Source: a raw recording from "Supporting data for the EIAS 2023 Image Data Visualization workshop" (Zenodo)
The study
There is no experiment behind this deposit. It is a mixed set of images for teaching visualization with Python and napari. From appearance and frame size, the movie is thought to be a Caenorhabditis elegans embryo from the challenge's confocal set Fluo-N3DH-CE; the file itself records no organism, label, scale or timing.

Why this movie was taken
The challenge collects recordings for testing programs that segment and track cells; this one was reused as a 2D example. It shows one embryo, untreated as far as recorded, in one greyscale channel: labelled nuclei, presumably histone-GFP marking chromatin. Cell outlines are not labelled. Each frame appears to be a maximum projection of a z-stack, so nuclei at different depths can overlap and depth is lost. There are 120 frames; published values for the matching sequence are 0.09 µm per pixel and 1 min per frame, giving about 0 to 119 min if frames are consecutive. Strain, temperature, age and orientation are unknown. Whole-image brightness steps down between frames 6 and 7 and slightly between 115 and 116, probably from acquisition changes. About 1% of pixels are saturated in the last frame. Contrast is fixed, with no denoising or registration.

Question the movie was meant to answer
Can individual nuclei be detected and followed from frame to frame, and how do their number, position, size and brightness behave over time?

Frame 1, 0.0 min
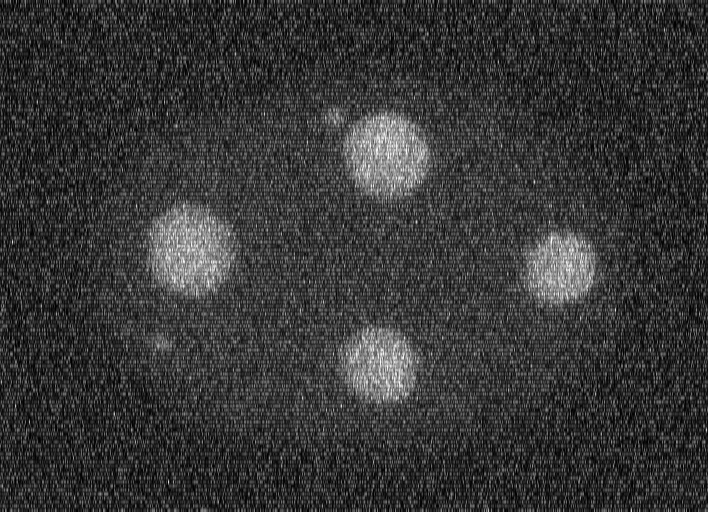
This is probably a four-cell C. elegans embryo, in which a single zygote has divided into a few cells with unequal fates. Cleavage subdivides a fixed volume inside a rigid eggshell, and maternally supplied proteins drive rapid cycles alternating between DNA replication and mitosis, with little or no gap phase. In known embryos, PAR polarity makes some divisions unequal and sets different cycle lengths: the AB daughters divide first, then EMS, then the germline precursor P2. The presumed histone-GFP marks chromatin, so following nuclei here tests whether that timing and lineage can be read without cell outlines.

At this moment all four cells appear to be in interphase. Their nuclei are round and filled with diffuse histone signal, with no condensed chromosomes or metaphase plates, and they sit in the diamond typical of this stage. The two larger nuclei, about 8 µm across on the published scale, probably belong to ABa, at one end, and ABp, on one flank. The opposite flank would be EMS, and the smaller nucleus at the far end P2. Those identities are inferred from size and arrangement, and the coming division order should test them. Two small, faint chromatin spots, one beside the presumed ABp nucleus and one near ABa, are probably polar bodies, the discarded products of oocyte meiosis.

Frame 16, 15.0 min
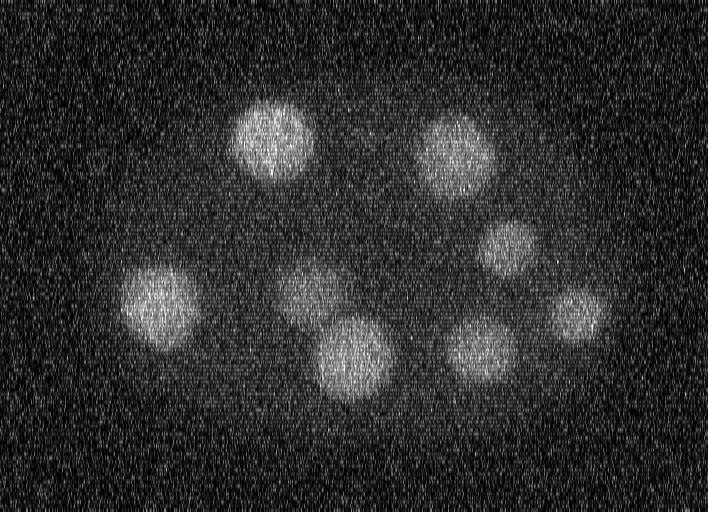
The embryo passes from four to eight cells in three waves of mitosis, and the order supports the earlier identities. ABa and ABp go first and together: their nuclei dim by 2 min while the surrounding cytoplasm brightens, and each has two chromatin masses by 5 min. EMS dims about 3 min later and has separated its chromatin by 8 min. P2 shows a metaphase plate at 10 min and two sets by 12 min. In known embryos, PAR polarity sets this delay by giving AB more mitotic activators and P2 stronger checkpoint restraint.

The dimming suggests that much of the label is soluble nuclear protein, released at envelope breakdown and re-imported as nuclei reform, so brightness does not report chromatin alone.

All eight nuclei are now round. The P2 daughters, probably C and P3, are smallest, being newest and in small cells. One ABp daughter has shifted past the fainter presumptive MS, probably at another depth.

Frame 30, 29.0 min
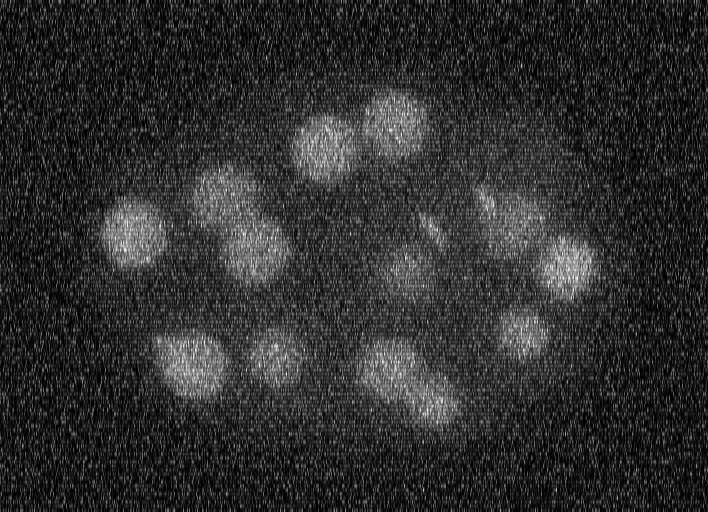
Four more waves of mitosis take the embryo from eight cells to nearly 15, and their order supports the assigned lineages. The four AB cells enter together: by 17 min their chromatin is condensed while the cytoplasm brightens, again fitting release of soluble nuclear label, and by 20 min they have become eight. MS lines up its chromosomes near 22 min and has separated them by 24 min, as E forms its own plate; both E daughters are visible by 27 min. C is at metaphase at 27 min and now in anaphase, its two thin chromatin plates parallel and moving apart, while P3 stays round and in interphase.

The germline cell therefore remains slowest. In known embryos, inherited PAR-dependent differences in cell-cycle regulators and cell size maintain this staggering.

The AB nuclei, now well reformed, are about 6–6.5 µm across versus 7–8 µm before division, close to the 6.3 and 7.7 µm reported for these generations [PMC4309120], probably because each smaller cell supplies less nuclear-import material.

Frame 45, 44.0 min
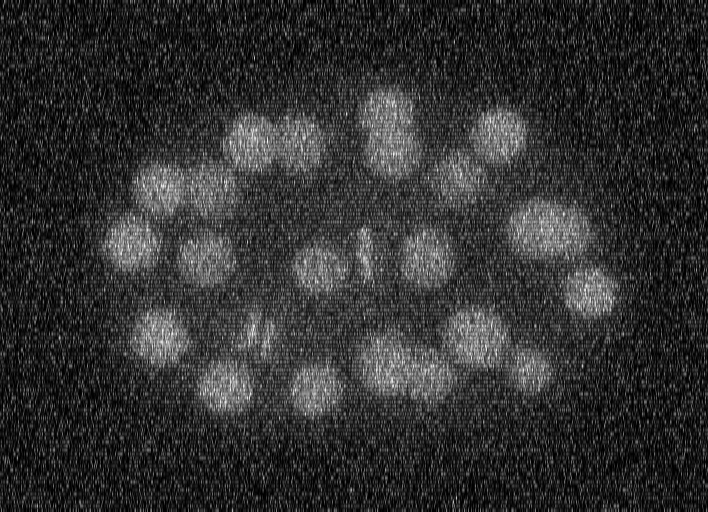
The embryo grows from 15 cells to about 24, and each lineage keeps its own clock. The eight AB nuclei break down again, so soluble label brightens the cytoplasm at 34 min, with some cells at metaphase and others already in anaphase. By 39 min they have given about 16 nuclei, some overlapping. AB cycles still take about 15 min, and the nuclei now reach only 5–5.5 µm.

P3 follows closely, at metaphase at 34 min and anaphase at 36, about 24 min after its own birth. Its daughters reform unequally: the larger, at the posterior end, is probably D, and the smaller, beside the presumed E daughters, P4. In known embryos, PAR polarity gives P4 less cytoplasm but the germ granules.

The MS daughters now divide slightly out of step, one in anaphase and one at metaphase, about 20 min after birth. The E pair stays in interphase; known E cells gain a gap phase before ingressing, but no ingression is evident yet.

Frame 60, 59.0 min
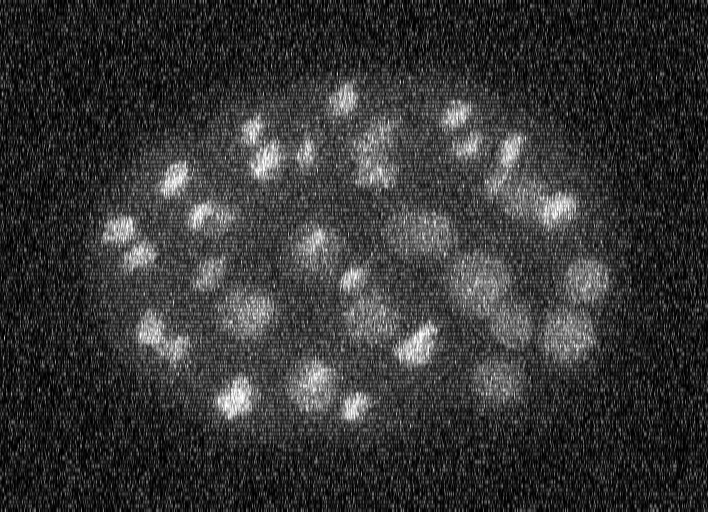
The embryo passes 24 cells and is on course for 44 as the AB lineage divides again, now more slowly. The two MS daughters finish separating by about 46 min and the C daughters separate chromatin around 52 min, giving about 28 cells. One AB cell reaches metaphase at 56 min; by 59 min most AB chromatin is compact plates or separating pairs, with one overlapping pair still condensing. AB cycles have thus lengthened from about 15 to 22 min, and synchrony is loosening. Dilution of maternal regulators and smaller nuclei probably slow replication.

The presumed E pair stays in interphase over 30 min after birth, its nuclei steadily drifting about 4–5 µm inward from the ventral side. Then the anterior one loses more than half its nuclear brightness at 58 min and is smaller at 59, the signature of envelope breakdown, while its posterior sister is unchanged. P4 shifts toward the space beneath them while D moves ventrally, arguing against simple rotation in the image plane. This fits early gastrulation: in known embryos, apical myosin contracts the E cells inward while neighbours cover them, though lost depth leaves ingression unproven.

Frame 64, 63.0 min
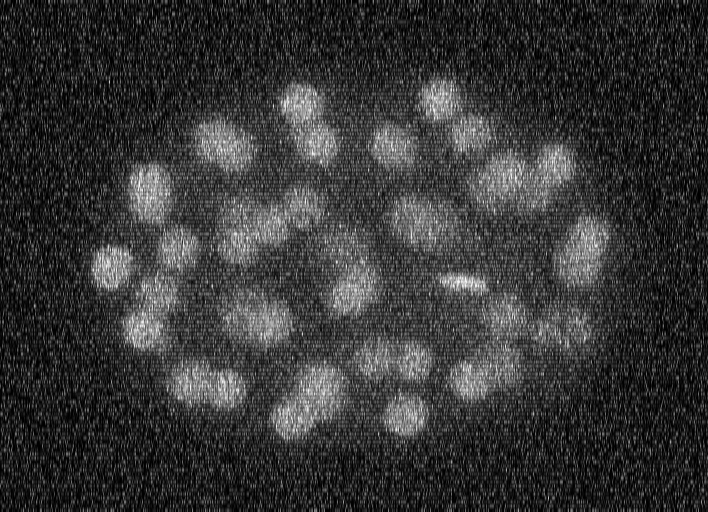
The AB lineage completes its wave and restarts interphase while the presumed E cells go through their delayed mitosis, one after the other. One of the last AB cells aligns its chromosomes at 60 min and has separated them by 61. By 63 min AB daughter nuclei are round and refilling with label as the cytoplasmic haze fades, fitting envelope reassembly and re-import. If all AB cells divided, the embryo has about 45 cells, though overlap prevents a full count.

The anterior E cell, already compact at 59–60 min, probably splits by 61: a small faint nucleus appears ventrally, about 4 µm from a second product that overlaps AB chromatin. The posterior E nucleus is intact at 61 min, mottled at 62 and a thin metaphase plate at 63. Cycles of roughly 35 and 38 min approach the 40–42 min known for Ea and Ep, which depends on WEE-1.1 [PMC4152275]. The posterior plate lies along the embryo's long axis, so its spindle should point across it; known E daughters divide left–right [PMC4817974]. A large posterior nucleus also becomes faint and patchy; with both E cells accounted for, it is probably D entering mitosis.

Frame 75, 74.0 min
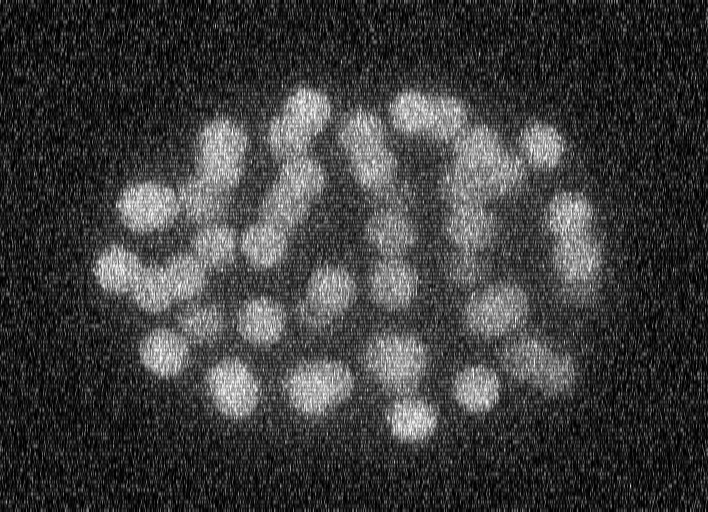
The AB lineage stays in interphase while scattered internal and posterior cells divide, so cleavage has become a set of separate lineage clocks. The posterior presumed E cell, at metaphase at 63 min, has split by 64; its chromatin sets are about 6 µm apart at 65 and 7 µm at 66, across the embryo's long axis, as its plate predicted. The patchy posterior nucleus condenses by 65 and has two faint chromatin sets about 4.5 µm apart at 66, fitting D about 31 min after its birth.

A cluster of interior mitoses follows. An anterior nucleus holds a plate at 67 min and leaves a compact chromatin mass at 68 that is a faint round nucleus by 70; a second cell forms a plate at 68 and has split by 69; a third forms an oblique plate at 70 and separates by 71. A bright streak in a ventral nucleus at 68 may be a fourth. These are probably the MS granddaughters' births, 22–25 min after the MS daughters divided, matching the known short MS cycle [PMC4152275] rather than a late E sister.

AB nuclei brighten without visible plates, consistent with continued import of label. Some shift closer together, but projection cannot distinguish cell migration from embryo rotation.

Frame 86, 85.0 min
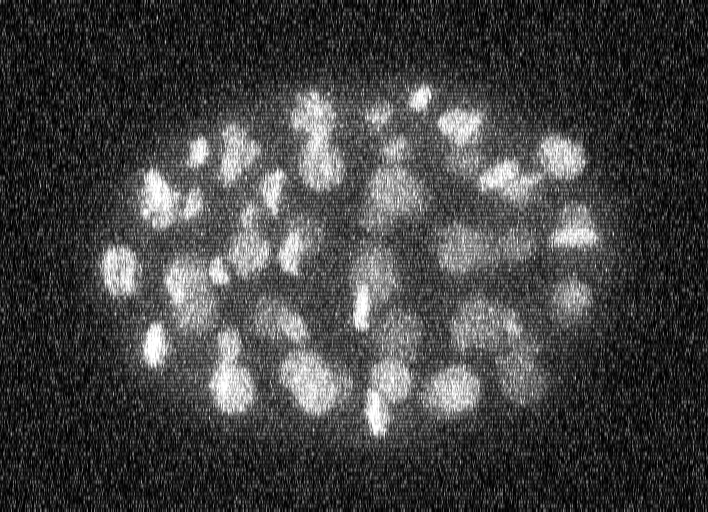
The AB lineage starts its next wave of mitosis, after several internal and posterior cells have divided on their own clocks. A central nucleus and a posterior-dorsal one become thin plates at 78 min, and each has two separated chromatin sets by 80. A far-posterior cell turns patchy at 80, holds a thin chromatin plate at 82 and shows a small round nucleus again by 84. The posterior cells are probably C granddaughters, about 26–30 min after C's daughters divided; the central cell could instead belong to MS.

AB nuclei stay round until one turns mottled at 81 min. A few hold condensed chromosomes at 83, and by 85 compact plates and separating sets are spread along the embryo, beside nuclei still rounded or condensing. The AB cycle has thus lengthened again, from about 22 to 25–28 min, and the remaining synchrony probably comes from shared ancestry and similar cell-cycle regulators.

Fainter interior and posterior nuclei remain in interphase, including the probable E and D daughters, as expected for slower lineages. If every AB cell completes this division, the embryo will exceed 80 cells.

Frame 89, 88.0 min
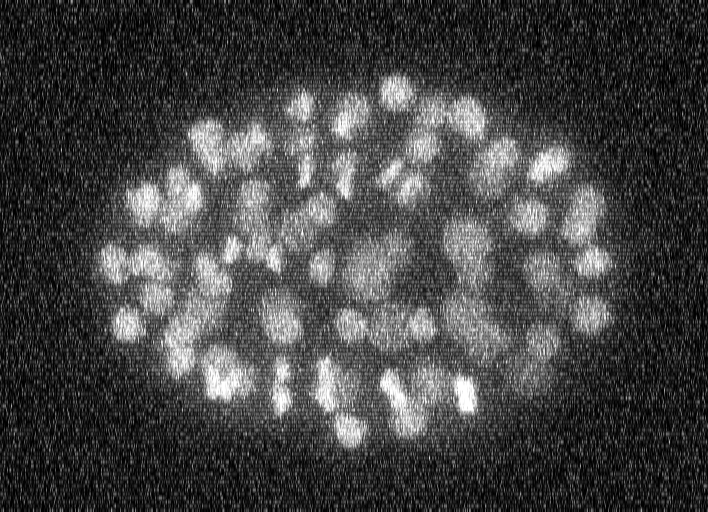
The AB wave passes from chromosome segregation to nuclear reassembly across most of the embryo, while a few late cells are still dividing. The central plate has two chromatin sets about 5 µm apart by 86 min and two round nuclei about 6–6.5 µm apart by 88. A far-posterior plate, as bright as AB chromatin, also separates by 86, and a dimmer posterior cell below it, patchy at 85, has two small sets at 86; this one is probably a late C granddaughter division. In known cells, APC/C-driven cohesin cleavage frees all sister chromatids together, which explains why separation takes only about a minute.

Cells along one flank lag: their round nuclei condense at 86 min, one forms a plate at 87 and is two parallel sets by 88, and neighbours still hold compact plates. From first condensation near 81, the wave now spans at least 7 min, so AB synchrony keeps loosening, probably as sublineages acquire different cycle lengths.

The larger, fainter interior nuclei, including the probable E daughters, stay in interphase, so they are not following the AB clock. The embryo is probably nearing 80 cells, though overlap prevents a reliable count.

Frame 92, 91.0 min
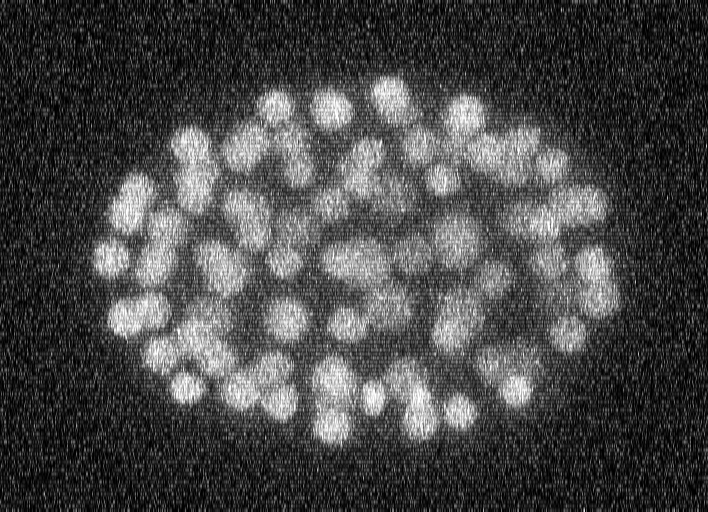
The AB wave closes as its last dividing cells separate their chromosomes and rebuild nuclei. On the lagging flank, one compact plate becomes two sets by 89 min and its neighbour splits by 90. The first pair moves from about 4 to 5.5 µm apart by 91, rounding and dimming as it goes, as expected when the spindle elongates and chromatin decondenses inside new envelopes. A posterior-dorsal cell also separates at 89. No plate remains visible at 91, so the wave lasted about 9–10 min from first condensation.

The new AB nuclei are only about 3.5–4 µm across at half-maximum brightness, smaller than their 4–4.5 µm predecessors, though they may still grow by import. If every AB cell divided, they number 64, in an embryo approaching 90 cells.

The larger, dimmer interior nuclei, including the probable E daughters, remain in interphase. Several posterior nuclei shift 2–3 µm around a nucleus-poor region, probably as crowded cells repack after division; without membranes, gastrulation movements cannot be distinguished.

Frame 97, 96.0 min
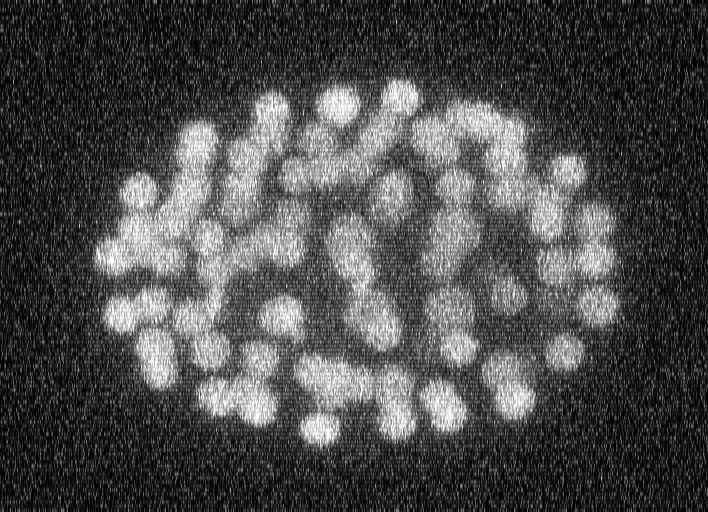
The embryo is largely between division waves, its cells rearranging, but interior mitosis is restarting at the end. The last compact chromatin of the AB wave, a small bright mass on the ventral margin, is no longer distinct by 93 min; it was probably a late anaphase product decondensing. AB nuclei remain round and under 4 µm across at half-maximum. At 96 min a narrow chromatin streak, and possibly a second, appears beside a nucleus-poor region in the anterior half, so at least one interior cell is probably at metaphase.

Overlapping nuclei slide apart, and the nucleus-poor area widens around one isolated nucleus as a neighbour moves about 4 µm toward the posterior. This space is probably unlabelled cytoplasm, partly of the mitotic cells, and is no evidence of a cavity. Many peripheral nuclei shift 1–2 µm in the same circumferential sense, dorsal ones toward the posterior and ventral ones toward the anterior, while several deep nuclei barely move. That difference argues against rigid in-plane rotation, but rolling about the long axis or active gastrulation movements could contribute.

The large, dim interior nuclei, including the probable E daughters, remain in interphase.

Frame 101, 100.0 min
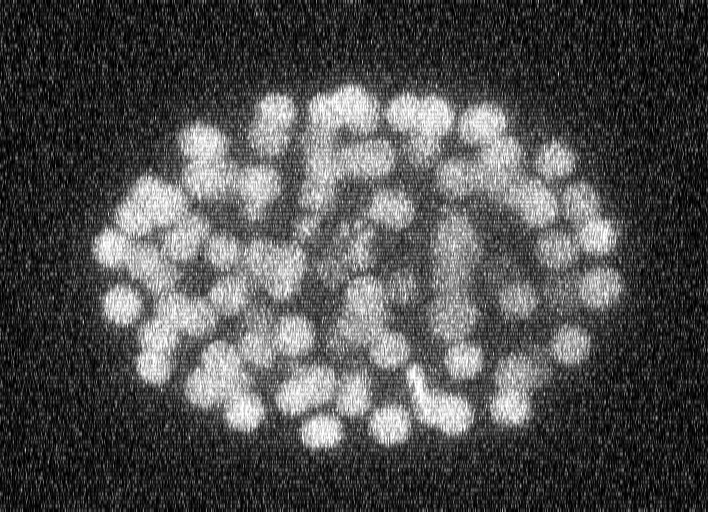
Slower internal lineages divide while AB nuclei stay in interphase. The interior chromatin streaks of 96 min give way to small compact masses on both sides of the isolated anterior nucleus at 97–98 min, probably anaphase products of one or two cells; one is a faint, round nucleus by 100. Farther dorsally, another interior cell forms an oblique metaphase plate at 98 min and has two chromatin sets about 4 µm apart at 99. These are probably MS descendants, about 28 min after the suspected MS divisions at 68–72, though their parentage is not traced.

A large, dim central nucleus turns patchy at 100, suggesting chromosome condensation, and a ventral cell of unknown lineage forms a bright, thin plate. The likely E daughters remain intact.

The nucleus-poor area around the isolated nucleus, which probably included mitotic cytoplasm, is now refilling as new daughter nuclei form and neighbours shift.

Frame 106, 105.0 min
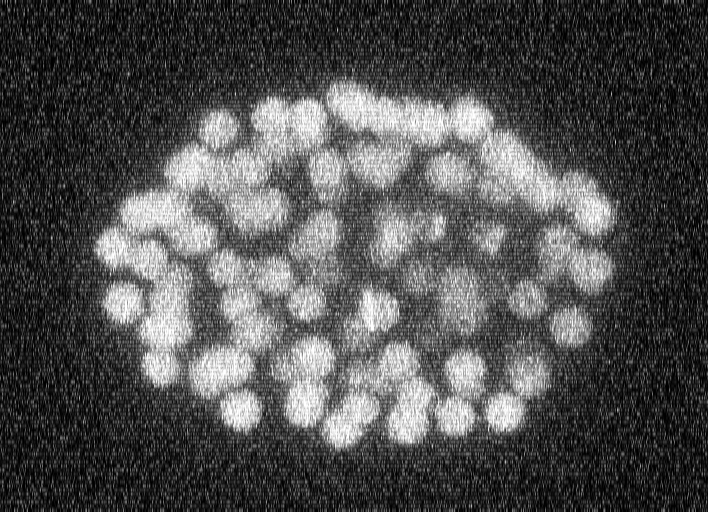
The internal lineages keep dividing in turn, and one probable E daughter now enters mitosis while AB nuclei stay round. The patchy central nucleus aligns as a plate at 101 min and has two chromatin sets about 4 µm apart at 102 and 6 µm at 103, along the embryo's long axis, before both products merge with overlapping nuclei. The ventral cell's plate separates at 101 and its chromatin soon merges into neighbouring nuclei.

The more dorsal of the two large, dim nuclei thought to be E daughters turns patchy at 102 min, clumps at 103, forms a plate at 104 and splits along the long axis by 105, its sets about 5 µm apart. Its roughly 40-minute cycle and this orientation fit known E granddaughter formation: a left–right division followed, usually, by an anterior–posterior one [PMC4817974]. Its presumed sister stays intact, so the pair is at least slightly asynchronous.

The earlier central divider, about 41 min after the anterior E cell split, could be one of that cell's daughters, or MS. Beside it ventrally, a compact mass at 105 over a round nucleus is probably another plate.

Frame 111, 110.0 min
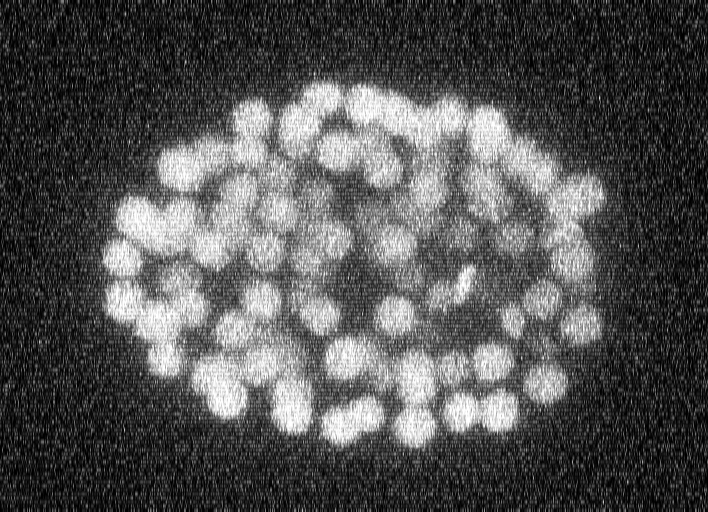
The second large, dim nucleus thought to be an E-lineage sister now divides, about 3 min behind its partner, while AB nuclei remain in interphase. It is still rounded at 106 min, forms a plate across the embryo's long axis at 107, and has two chromatin sets about 5 µm apart along that axis at 108. By 110 the daughters are about 7 µm apart, small and dim, probably through continued spindle elongation and nuclear reassembly. The matching orientation supports the pair's identity; the earlier dorsal sister's products have also become faint, round nuclei.

A further cell beside the new anterior daughter clumps its chromatin at 109 and holds a bright, thin plate at 110. Its nucleus overlapped the E sister before, as a second dim nucleus behind the plate. It could be another E-lineage cell or P4, which lay nearby and in known embryos divides after a long cycle, but neither is traced.

The compact ventral mass seen at 105 is gone by 106 without a resolvable separating pair, so its outcome is hidden among overlapping nuclei.

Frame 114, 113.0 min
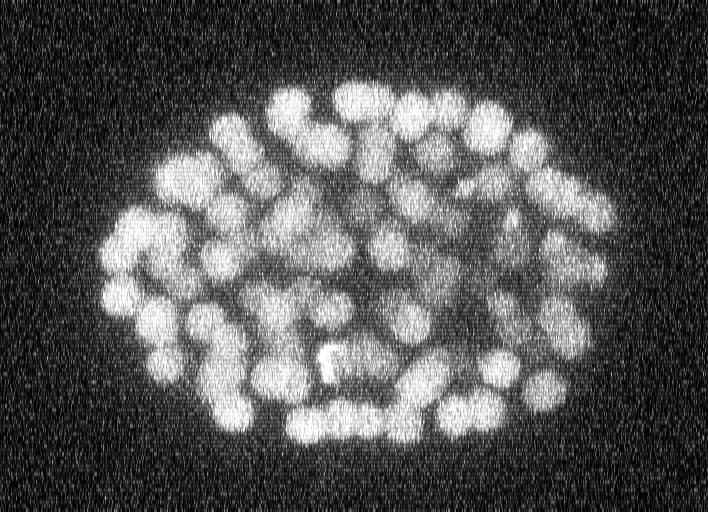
The embryo's slow posterior lineages keep dividing, and an AB-like cell may be opening the next wave. The central plate beside the last E division splits by 111 min, its chromatin sets about 5 µm apart along the embryo's long axis. By 113 they are dim and about 6 µm apart, as nuclei reform. With the divisions at 102, 105 and 108, that makes four nearby cells splitting along this axis within 10 min, as expected of four E cells becoming eight. This favours E over P4, though without depth neither is proved.

A posterior-dorsal cell forms an oblique plate at 111, separates at 112 and has sets about 5 µm apart at 113. A neighbour nearer the posterior pole condenses at 111 and by 113 has probably given two small nuclei, also about 5 µm apart. These could be D daughters, about 46 min after birth, or C descendants.

A bright ventral nucleus, still rounded at 112, is a thin plate at 113. Its brightness suggests AB, about 31 min after the previous wave's first plates. Other AB nuclei remain in interphase, but anterior-dorsal ones shift about 1–3 µm anteriorly, probably repacking.

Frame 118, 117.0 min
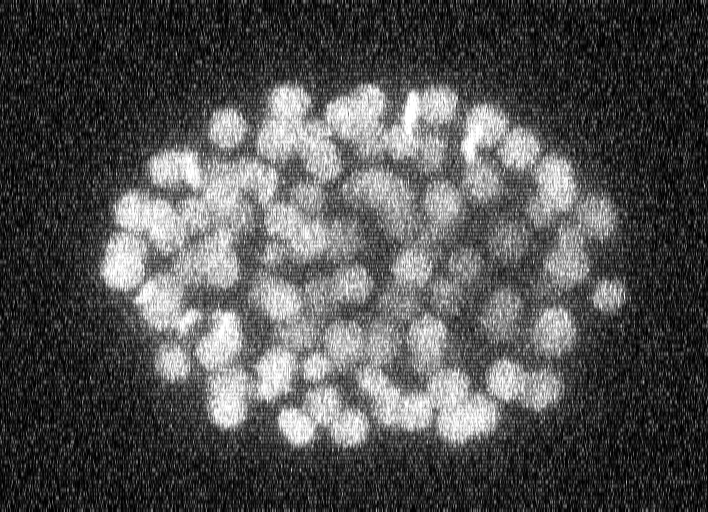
The AB-like nuclei now appear to open a new wave of mitosis, with the ventral cell leading. Its chromosomes stay compact at 114 min and separate by 115 into two sets about 5 µm apart along the embryo's long axis. By 117 the anterior set is a small, dimmer nucleus, as expected when envelopes reform. At the anterior-ventral edge, a nucleus holds a bright patch at 116 and two compact masses about 4–5 µm apart flank an overlapping nucleus at 117, probably another anaphase. Two thin dorsal plates and a third near the anterior-dorsal edge also appear at 117, despite the slight acquisition dimming, so they are real condensation.

The dorsal plates lie across the long axis, predicting anterior–posterior division, usual in late AB cells. Counting from the previous wave's first plates near 82–83, the AB cycle is roughly 30–34 min, continuing its lengthening.

The dim interior nuclei, including presumed E daughters, remain in interphase. One small nucleus, probably a daughter of the posterior division at 111–113, moves about 2 µm to the posterior tip as it reforms.

